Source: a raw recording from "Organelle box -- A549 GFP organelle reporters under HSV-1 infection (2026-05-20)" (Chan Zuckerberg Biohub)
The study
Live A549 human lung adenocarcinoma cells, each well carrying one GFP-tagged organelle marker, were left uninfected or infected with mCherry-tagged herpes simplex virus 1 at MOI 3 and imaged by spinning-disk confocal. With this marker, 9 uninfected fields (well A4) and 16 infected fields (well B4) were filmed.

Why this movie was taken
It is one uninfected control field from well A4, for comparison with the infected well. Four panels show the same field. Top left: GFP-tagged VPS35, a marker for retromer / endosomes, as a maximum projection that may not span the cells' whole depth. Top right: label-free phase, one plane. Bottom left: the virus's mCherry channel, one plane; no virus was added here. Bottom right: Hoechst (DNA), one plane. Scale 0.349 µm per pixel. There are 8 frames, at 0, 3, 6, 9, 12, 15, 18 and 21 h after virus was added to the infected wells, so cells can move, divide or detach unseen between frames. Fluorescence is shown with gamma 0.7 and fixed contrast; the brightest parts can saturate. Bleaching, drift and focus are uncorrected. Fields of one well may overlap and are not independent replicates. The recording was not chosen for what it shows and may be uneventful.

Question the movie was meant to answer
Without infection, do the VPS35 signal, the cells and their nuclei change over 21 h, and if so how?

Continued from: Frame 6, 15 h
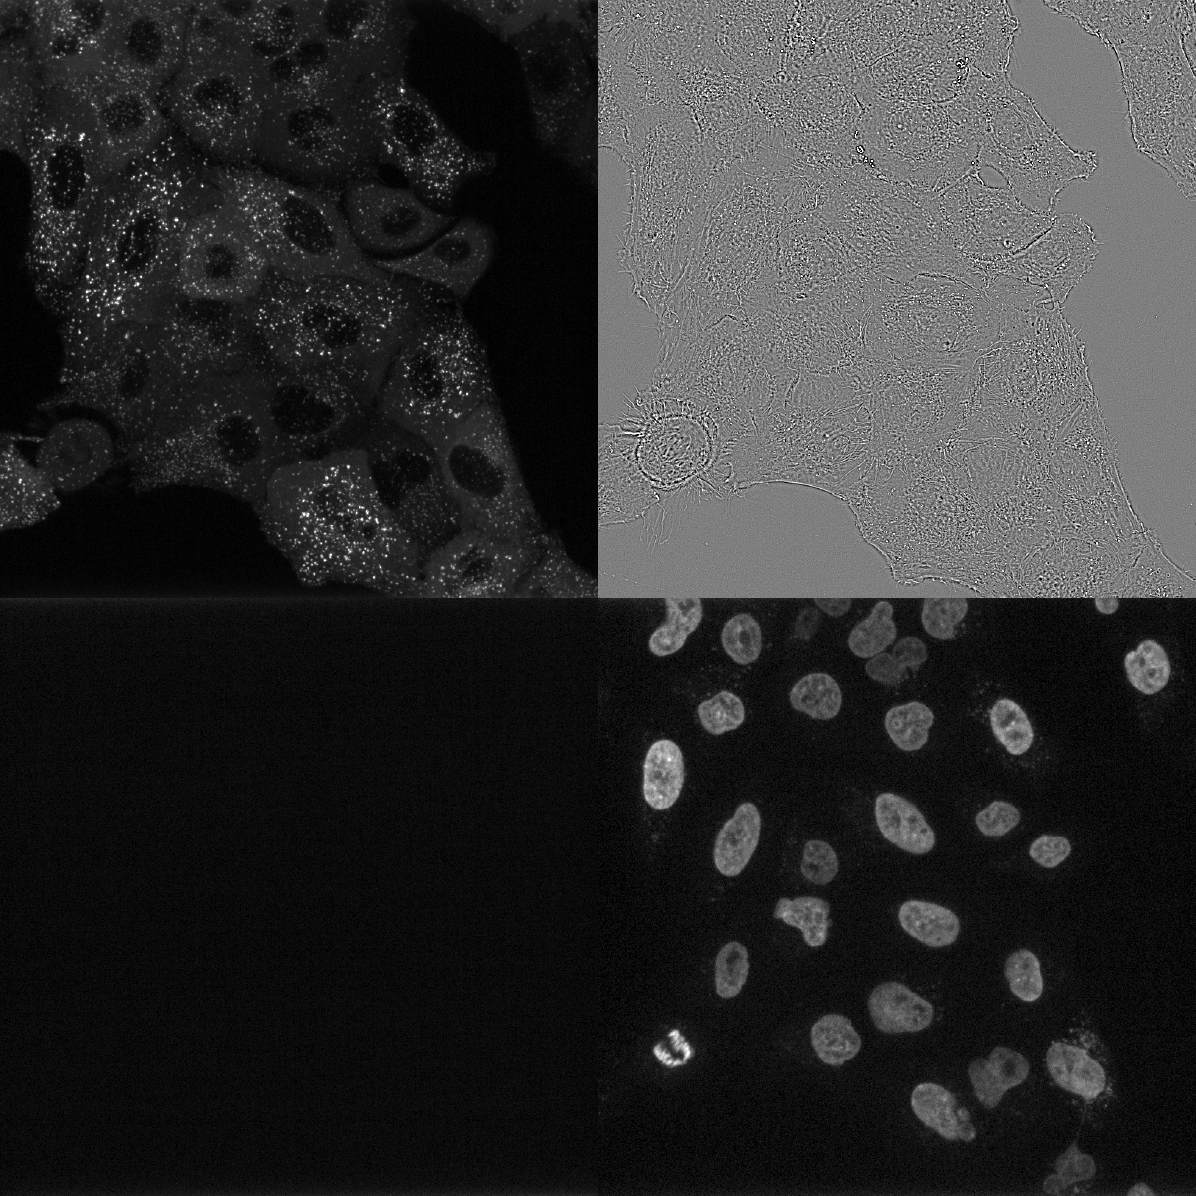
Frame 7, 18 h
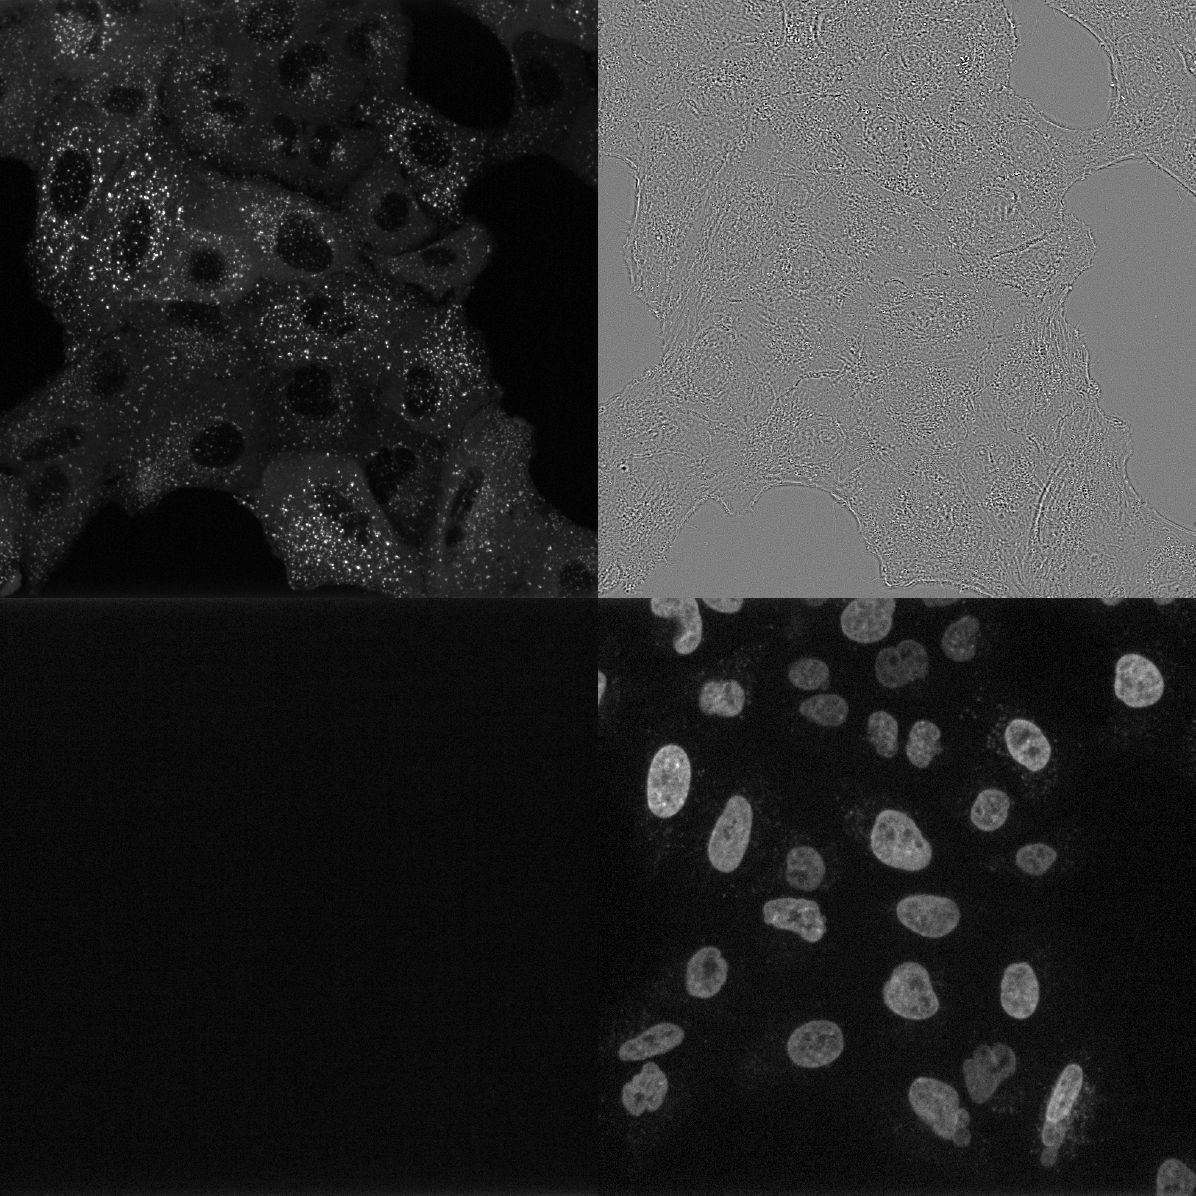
The mitotic cell at the lower-left edge has completed division: two decondensed nuclei, one elongated and one lobed, replace the chromosome ring, and its daughters have spread. Their VPS35 haze again spares the nuclei, as expected once rebuilt envelopes exclude the soluble pool. Sparse puncta among the haze give no sign of lasting retromer loss.

Two upper cells probably divided too, since single nuclei have become closely spaced pairs of smaller ones. In the pair nearer the right edge, VPS35 puncta cluster beside both nuclei, resembling the 3 h pattern. The mother already had a looser cluster beside her nucleus at 12 and 15 h, so the daughters may have shared out an existing endosome group.

The island has also joined the neighbouring cells at upper right, cutting off a small gap at the field edge, probably by lamellipodial spreading.

The strand near the lower right is no longer visible. Its upper nucleus is now narrow, with dim DNA lobes at its lower end. Either the linked nuclei drew together or the upper one is blebbing while its partner left the plane, so the chromatin-bridge reading stays unproven. Faint Hoechst dots are now common around intact nuclei, as expected for dye collecting in lysosomes. VPS35 remains punctate elsewhere; mCherry stays empty.

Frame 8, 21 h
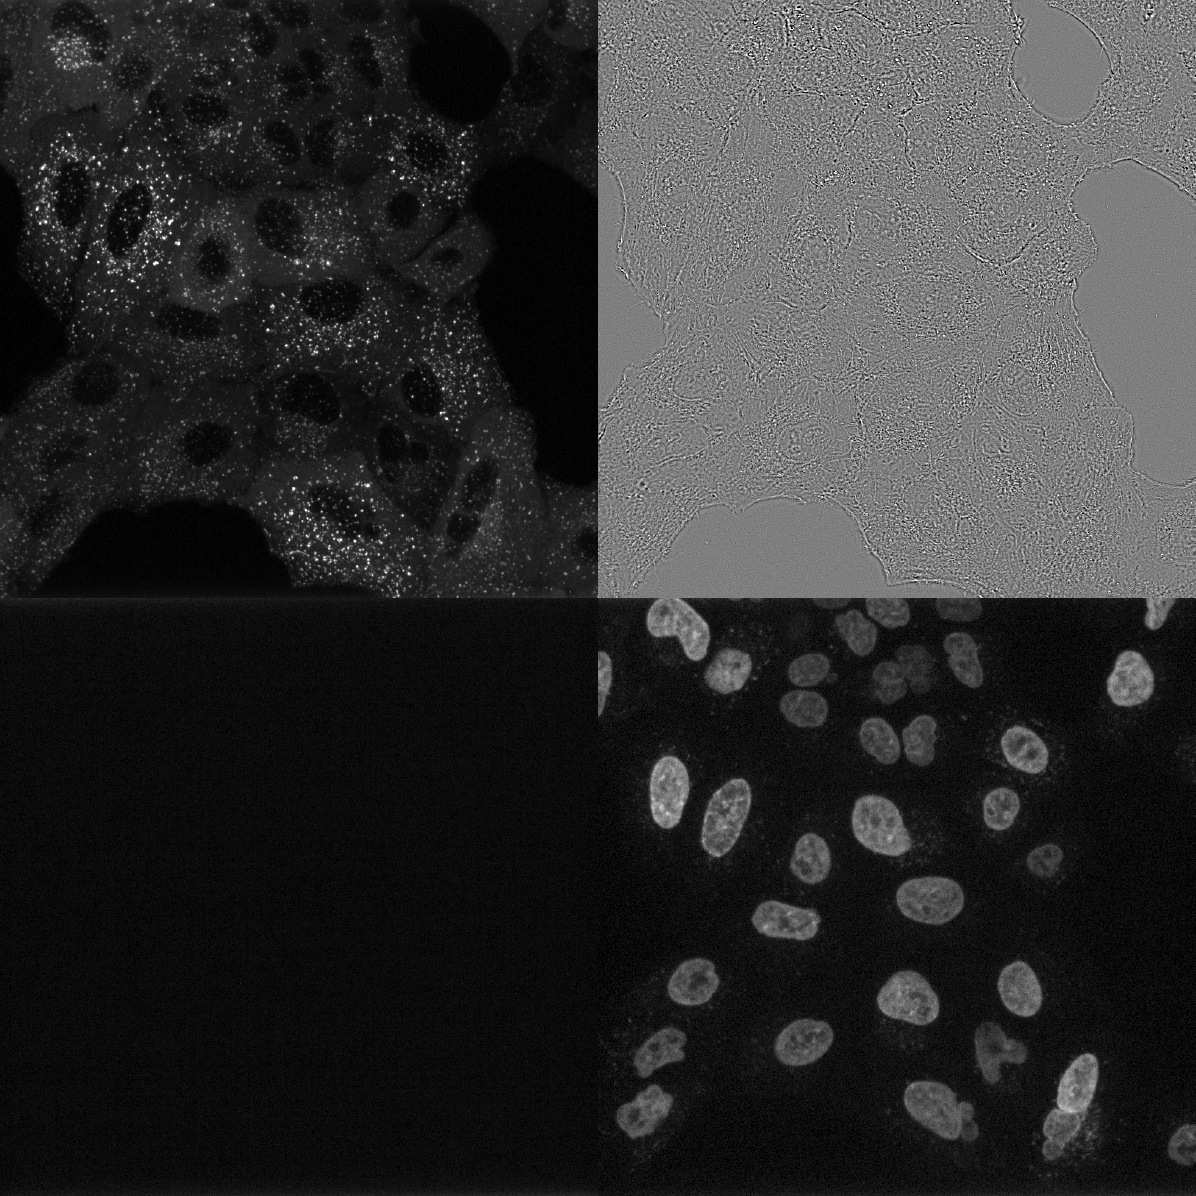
The island is still proliferating at the end of the recording: a large upper nucleus has given way to two smaller, adjoining ones, probably daughters. The dim lobed nucleus beside it now appears as two overlapping bodies, from division, separating lobes or a change of focus.

In the nuclear pair that had flanking VPS35 patches at 18 h, the nuclei have enlarged and the patches have spread into looser groups, one still clearly one-sided. A dense patch also persists beside the notched nucleus near the upper-left edge, tentatively followed from the first division, so VPS35 clustering is not just a brief post-division state.

Near the lower right, the narrow nucleus is oval again and touches a larger, lobed DNA body; VPS35 haze is excluded from both. Linked nuclei drawing together now seems likelier than simple blebbing, but a bridge remains unproven. Hoechst dots surround several intact nuclei, favouring lysosomal dye.

Across 21 h without infection, nuclei divided, moved and reshaped, and cells came to cover about 77% of the field, from 55%. VPS35 stayed punctate and variable between cells, with no obvious field-wide redistribution; its haze and punctum density fell by about a sixth, mostly by 12 h, which bleaching, dilution or spreading could explain. mCherry remains empty.

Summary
VPS35 is the scaffold of retromer, which in other work sorts receptors out of endosomes and away from lysosomes. In these uninfected A549 cells, GFP-VPS35 kept a membrane-bound pool, seen as puncta, over a soluble haze excluded from interphase nuclei.

Around this stable pattern, the island grew and rearranged. A contracted cell in late mitosis at 0 h was replaced by two flattened daughters at 3 h, which carried dense VPS35 patches and probably moved apart by 6 h. Further divisions were inferred from paired small nuclei at 9, 12, 18 and 21 h. A second mitosis was caught at 15 h: the cell rounded up around a chromosome ring, and VPS35 haze no longer spared a nuclear area, consistent with nuclear-envelope breakdown. By 18 h its daughters had spread and their nuclei excluded the haze again. The cells closed most of the central gap between 0 and 6 h, and by 18 h they had joined their neighbours at upper right.

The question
The movie answers this partly. The cells and nuclei clearly change: cells crawl, spread and divide, while nuclei round up, lobe, enlarge after division and shift position (0, 6, 12, 15 and 21 h). Cell coverage rose from about 55 to 77% of the field. VPS35 stays punctate and variable between cells, with no obvious field-wide redistribution between 0 and 21 h. Its clearest change is local and follows mitosis, at 15 and 18 h. Field-wide, detected puncta fell from about 75 to 62 per 1000 µm² of cell area and the haze dimmed by about a sixth, mostly by 12 h. Two other uninfected fields of this well dimmed similarly, so bleaching, dilution by growth or cell spreading may explain it. Nuclear Hoechst also dimmed, while extranuclear dots became commoner. Three-hour gaps make lineages tentative, and one field cannot represent the well. The mCherry channel stayed empty throughout.

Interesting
1. Dense VPS35 patches lie beside presumed daughter nuclei at 3 and 18 h, but they are not clearly a post-division state. An undivided cell has an equally dense patch at 3 h, the mother of the 18 h pair had a looser one at 12 and 15 h, and one daughter appears to keep hers to 21 h. Juxtanuclear endosome groups may be long-lived and shared out at division, perhaps held at centrosomes by dynein. Confidence is low to moderate, since this rests on tracking across 3 h gaps. Filming every few minutes with a centrosome marker, with and without dynein inhibition, would test this.

2. Two lower-right nuclei touch at 0 h, separate by 6 h, share a Hoechst strand at 9 to 15 h, and by 21 h an oval nucleus again touches a lobed DNA body. A cell outline in the VPS35 haze lies between them at 12 and 15 h but is not seen at 18 and 21 h. They may be linked by a chromatin bridge that opposes separation. Confidence is low to moderate, since cell boundaries and depth are uncertain. Z-stacks with histone, lamin and membrane markers, then bridge cutting, would test it.

3. A bright-punctum cell at the island's lower edge appears to keep both its VPS35 pattern and small DNA bodies beside its nucleus from 0 to 21 h. Both may be long-lived states. Confidence is moderate for persistence, but low for any link. Lineage tracking with lamin and endogenous VPS35 staining would separate expression level from endosome load.

